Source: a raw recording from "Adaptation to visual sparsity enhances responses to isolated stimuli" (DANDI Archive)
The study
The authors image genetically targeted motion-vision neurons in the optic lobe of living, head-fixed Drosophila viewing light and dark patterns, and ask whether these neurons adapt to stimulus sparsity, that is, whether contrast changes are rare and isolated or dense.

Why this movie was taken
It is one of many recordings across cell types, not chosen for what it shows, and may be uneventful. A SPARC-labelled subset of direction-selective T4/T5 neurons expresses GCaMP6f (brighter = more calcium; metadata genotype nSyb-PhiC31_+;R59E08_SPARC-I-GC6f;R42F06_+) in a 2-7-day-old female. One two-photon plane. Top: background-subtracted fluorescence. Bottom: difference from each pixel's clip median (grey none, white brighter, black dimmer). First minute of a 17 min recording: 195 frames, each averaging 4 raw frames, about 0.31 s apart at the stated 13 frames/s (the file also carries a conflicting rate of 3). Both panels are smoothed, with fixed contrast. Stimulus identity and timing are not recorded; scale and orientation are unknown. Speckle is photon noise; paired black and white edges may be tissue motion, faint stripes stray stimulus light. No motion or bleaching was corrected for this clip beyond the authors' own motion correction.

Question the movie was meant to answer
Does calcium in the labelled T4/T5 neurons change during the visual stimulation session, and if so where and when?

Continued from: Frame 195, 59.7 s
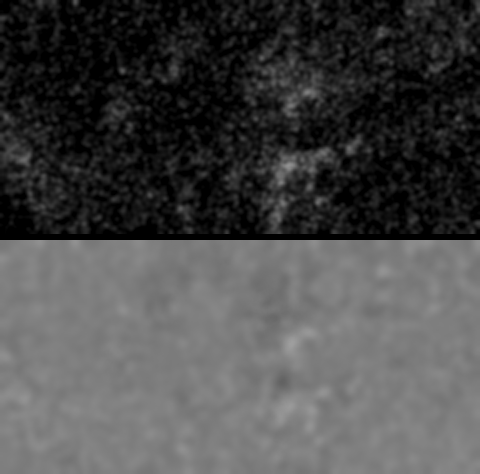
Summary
T4/T5 neurons compare inputs from neighbouring points in visual space and signal local motion direction. Depolarization admits calcium, which GCaMP6f reports. The sparsely labelled arbors stayed near rest for about 10 s, then responded in shifting combinations from 10.5 to 25 s, including a strong, brief pulse below the upper clusters at 23.7 s and a sequence from the low stalk through the loop at its foot to the side branch by 24.9 s. After a lull, activity began on the outer side branch at 34.2 s and reached the stalk top at 34.8 s, neighbouring sites, a distant arbor and its probable neurite at 35.1 s, then an upper-group arbor and the horseshoe at 35.7 s. The central arbor pulsed repeatedly from 37.5 to 44 s together with an upper cluster. A last burst ran from the far-edge arbor at 45.8 s to the stalk at 47.1 s and part of the central arbor by 47.4 s. From 51.7 s the cells stayed near rest. Local visual drive probably explains much of this, with pumps and buffers clearing calcium between responses: brief pulses lost about three-quarters of their signal in 0.6 s. Small depth shifts altered some outlines.

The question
Yes, calcium changes, mainly at 10.5–25, 34–36.6 and 37.5–49 s. The active sites include the central arbor, upper, lower and far-edge arbors, horseshoe, and the stalk with its loop and side branch. The frames at 23.7, 35.1 and 40.3 s show different active sets, while those at 0.0 and 59.7 s show near-rest. Compact arbors filling and fading in place, while others stay quiet, support real transients; thin outlines and weak changes are less secure. A visual cause has indirect support. Photon noise in unlabelled tissue, which probably follows stray stimulus light, rises at about 8–13 and 31–34 s and falls at about 23–27 and 46–51 s, and nearly all activity lies within the high-noise periods. In a second fly's first minute the noise follows almost the same course (r = 0.94), and its T4/T5 arbors respond most strongly around the same rises and falls. The stimulus identity is still unrecorded, so the movie cannot separate T4 from T5 or test adaptation to sparsity.

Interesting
1. The central arbor and an upper cluster pulsed together near 38.8, 40.3, 42.2 and 44.0 s, with a smaller rebound at 40.9 s, while noise was steadily high; the second fly was largely quiet then. A local flickering or moving pattern could pace them, or a rhythm linked to the fly's own movement could. I am fairly sure of the pulses and of their irregular spacing, unsure of their cause. Aligning them with stimulus and behaviour records, and imaging in darkness, would test this.

2. Near the first two noise changes activity tended to cross the field one way (11–13 and 23–25 s), and near the last two the other way (34–36 and 45–48 s). Three of these four sideways directions were also clear in the second fly. A bright edge and then a dark edge drifting one way, then both drifting back, could do this, and would predict T4 responses while light rises and T5 responses while it falls. Confidence is moderate for the reversal and low for the edge types. Receptive-field mapping with bright and dark edges moved in opposite directions would test it.

3. A thin process beside the stalk brightened with the central arbor at 14.8, 38.5, 40.3 and 42.2 s, but not clearly with the hooked band at 47.7 s, and a spot on its course flared at 35.1 s while the central arbor was quiet. Overlapping cells, or one cell with separate calcium compartments, could explain this. The pairing is likely; the explanation is open. Single-cell tracing and fast volumetric imaging with a calcium-insensitive marker could decide.

